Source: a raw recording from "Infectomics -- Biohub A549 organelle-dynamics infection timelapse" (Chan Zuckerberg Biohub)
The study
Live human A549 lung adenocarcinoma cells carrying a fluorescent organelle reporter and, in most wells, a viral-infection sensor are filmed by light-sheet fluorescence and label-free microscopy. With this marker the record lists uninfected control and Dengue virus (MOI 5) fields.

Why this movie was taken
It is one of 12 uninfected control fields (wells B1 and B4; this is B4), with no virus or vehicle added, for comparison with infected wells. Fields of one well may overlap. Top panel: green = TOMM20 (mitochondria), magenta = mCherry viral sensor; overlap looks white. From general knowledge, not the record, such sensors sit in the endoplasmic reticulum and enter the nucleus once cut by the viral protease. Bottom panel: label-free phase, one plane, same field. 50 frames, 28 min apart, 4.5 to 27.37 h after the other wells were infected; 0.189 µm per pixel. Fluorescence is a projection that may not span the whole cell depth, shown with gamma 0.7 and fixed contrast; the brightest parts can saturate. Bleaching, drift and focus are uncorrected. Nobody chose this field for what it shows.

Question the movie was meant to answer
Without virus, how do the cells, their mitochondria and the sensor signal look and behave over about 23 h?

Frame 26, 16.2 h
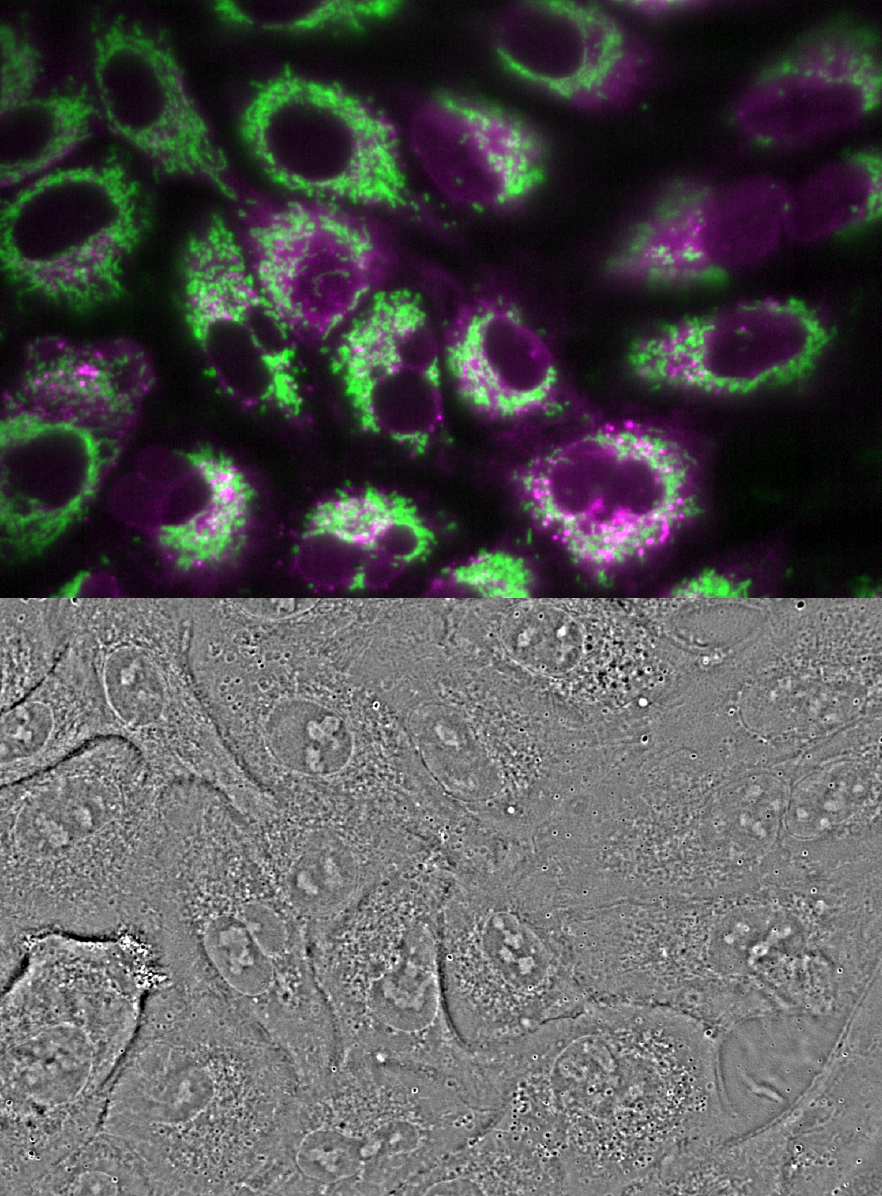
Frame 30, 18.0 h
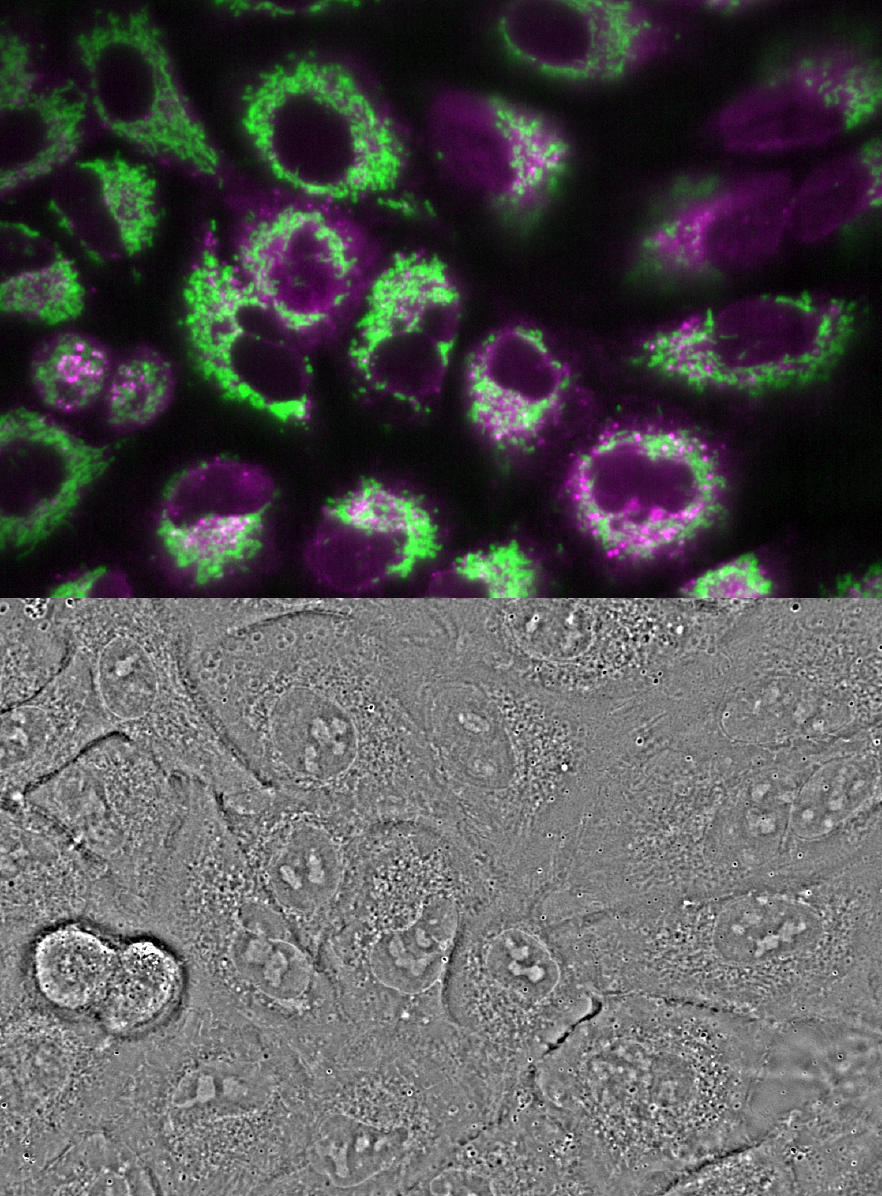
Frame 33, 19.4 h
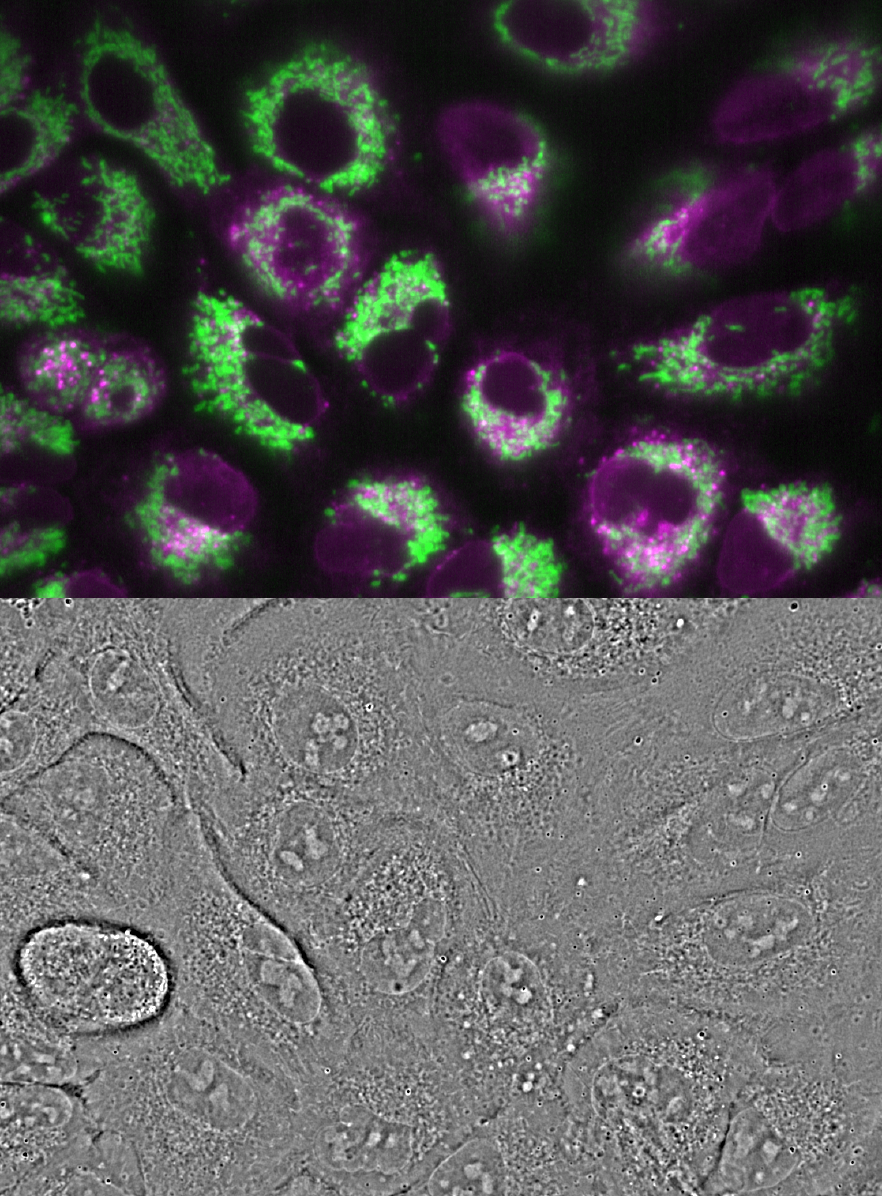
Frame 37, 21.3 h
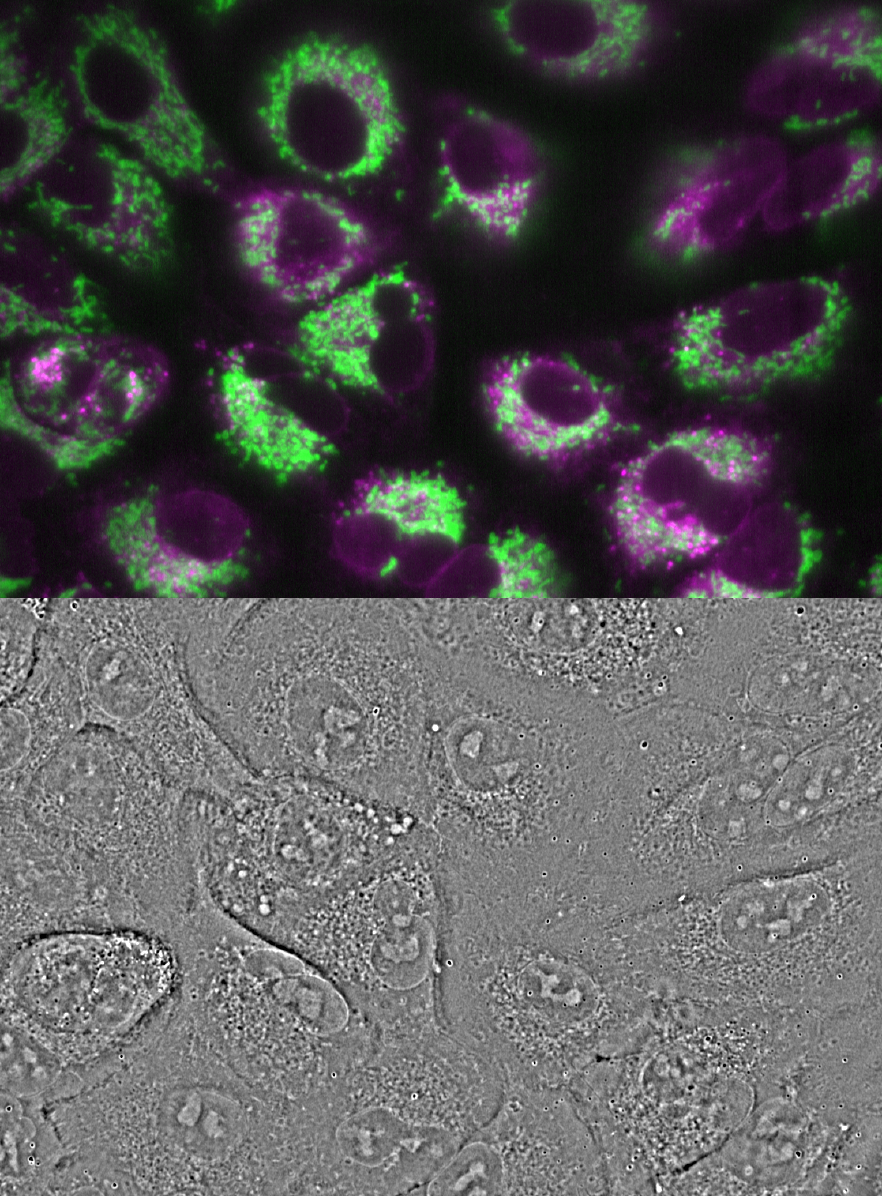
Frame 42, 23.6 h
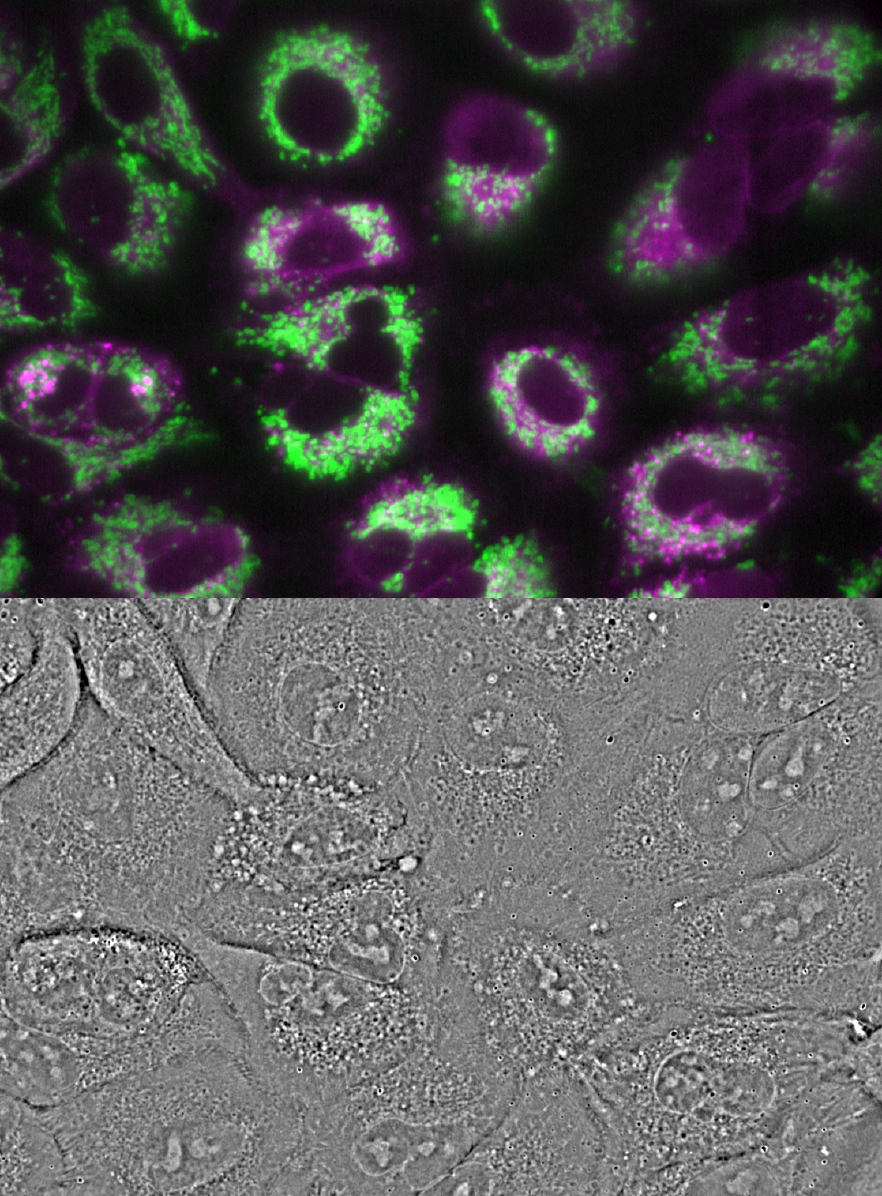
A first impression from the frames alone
A pair of neighbouring cells turns together as a doublet before one divides. Seen: the two lobed-nucleus cells sit side by side for about 12 h. Between about 16.6 and 23.2 h the line joining them swings to nearly perpendicular to where it began. Over the same hours the mitochondrial cluster and nucleus of each cell turn in the same sense: in one, mitochondria go from above the nucleus to beside it; in the other, from beside to beneath. The notes treat these as separate within-cell rotations, but shared direction plus orbiting looks more like one rotating pair. Known: coherent rotation of cell doublets is described mainly on micropatterns or in 3D culture. Inference: crowding as the sheet closed may have confined the pair enough to rotate; passive shear by the neighbouring blebbing cell is the main alternative.

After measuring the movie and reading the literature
Neighbouring cells swing around, but not as one
One pair of neighbouring uninfected lung cancer cells swung about 55–75 degrees around each other over some seven hours before one divided, but only one of the two cells ended up clearly turned, so over the whole episode they did not rotate as a unit.

The test the claim needs, that both cells' internal angles follow the pair axis, came out against it over the whole episode and for only half of it in favour. The second test, how often such pairs turn, could not be run reliably.

One pair (1 of 1) in a closing sheet of uninfected A549 cells does swing around its midpoint before one cell divides. The nuclear axis turns 53° counter-clockwise between frames 24-26 and 40-42; centres including mitochondria give 73°. Neighbours' bearings change by 17° or less net, in mixed directions, so this is not drift, although the upper neighbour shifts by up to 21° in between.

The left cell turns with it: 113° by nuclear lobes, 78-99° by landmark-free registration. The right cell ends almost where it began: -12° by lobes and +27, +1, +10 and -2° in four registrations. In frames 24-30 it turns clockwise in every measure, opposite to the pair. Separation falls from about 33 to 14 µm, so this is sliding and closing, not orbiting at fixed distance. Registration recovered known 20° rotations within 2° in 40 of 40 trials.

Evidence against my reading: in frames 30-42 pair, left cell and right cell all turn counter-clockwise, and across frames 26-42 the pair angle correlates with both lobe axes (0.88, 0.72). These are shared trends; frame increments do not correlate (-0.12, 0.14), and three-frame steps share one sign in 2 of 5 cases. The two methods disagree on when the left cell turns, so its timing relative to the pair is left open. A short coupled spell remains possible (about 20%).

Internal turning is not special to this pair: a lower-left neighbour turns about 80-100° the other way, and 2 of 6 cells measured have net turns of 45° or more.

Could the data handling produce it? A projection can alter apparent mitochondrial position, and saturation and touching clusters spoil mitochondrial centres at frames 40-42. The nuclear swing is visible in single-plane phase too, so it is real. Starting and ending frames were chosen around the event, and landmarks were not blind.

In 1 of 4 other control movies, same well, a nuclear pair in open space swings about 100° in 3.3 h, though it may be binucleate.

Best explanation, inferred (about 65%): neighbours slide past each other as the sheet fills, with one cell's contents turning. Cause is untested; neither crowding nor a push from the blebbing neighbour was measured. The record has no paper. The nearest opened paper, PMC8491951, already reports non-rigid, position-swapping doublet rotation without micropatterns; nothing general is left as new.

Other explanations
1. Short spell of coupled doublet turning in f30-42 (about 20%). For: same sense in all measures of pair, L and R in that half. Against: window chosen afterwards, one event; R's turn is mostly a burst at f33-36 with later reversal in most registrations; magnitudes differ (registration L -59 to -79, R -17 to -33, pair -34); block steps share sign in only 2 of 5; separation is shrinking.
2. Passive shear by the blebbing upper neighbour T as main cause (about 10%; could contribute to either). For: T touches the pair, its border with L advances, and its bearing shifts by about -19° over f24-30, like the pair axis in those frames. Against: T's net bearing change is -1° and its own registered turn is +10° green, +34° phase, the opposite sense to L. Force not measured.
3. Whole neighbourhood or stage turning (<3%). Against: mixed-sign bearing changes.
4. Identity swap or projection effect (<3%). Both nuclei were followed in fluorescence and in single-plane phase.
5. Crowding as cause: untested. The pair in a check turned in open space, which suggests crowding is not always needed, with the caveat that it may be binucleate.

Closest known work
Nearest: PMC8491951 (passages opened). MDA-MB-231 doublets in low-density two-dimensional culture 'almost invariably' rotate, about 7 turns in 900 min in the example, with reversals; the authors call it continuous position swapping rather than simple rigid rotation, and interpret confluent motility as partly neighbours moving past each other. Same: carcinoma cells, neighbours exchanging position, changing separation. Differs: cell line, many turns rather than a fraction of one, and no nuclear or mitochondrial angles in the passages read. Left as new: only one A549 example with internal angles, which do not show coupling overall.
PMC9943890 (passages opened): unconfined T84 clusters rotate coherently. Differs: whole colonies, not a pair in a closing sheet.
PMC7075903 (abstract only): swirl-like correlations in epithelial sheets from uncoordinated motility. PMC4686989 (abstract only): model of coherent rotation under confinement.
Interphase nuclear rotation is known to me from general knowledge; four searches returned no direct paper, so it is an untested lead.

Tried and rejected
Automatic TOMM20 blob tracking for a frequency of pair turning: failed the known case and crashed on some fields in one or both settings. Watershed mitochondrial centroids for L and R at f40-42: clusters touch and bearings jump 60-100° per frame. Candidate in field_B_1_002001 f24-38: no coherent doublet by eye. Sister pair in field_B_4_001001: settles together with slow tilt, no sustained turn by eye. Not run: blind second annotation of landmarks; traction or junction imaging (not in the data). One search refused for quota.

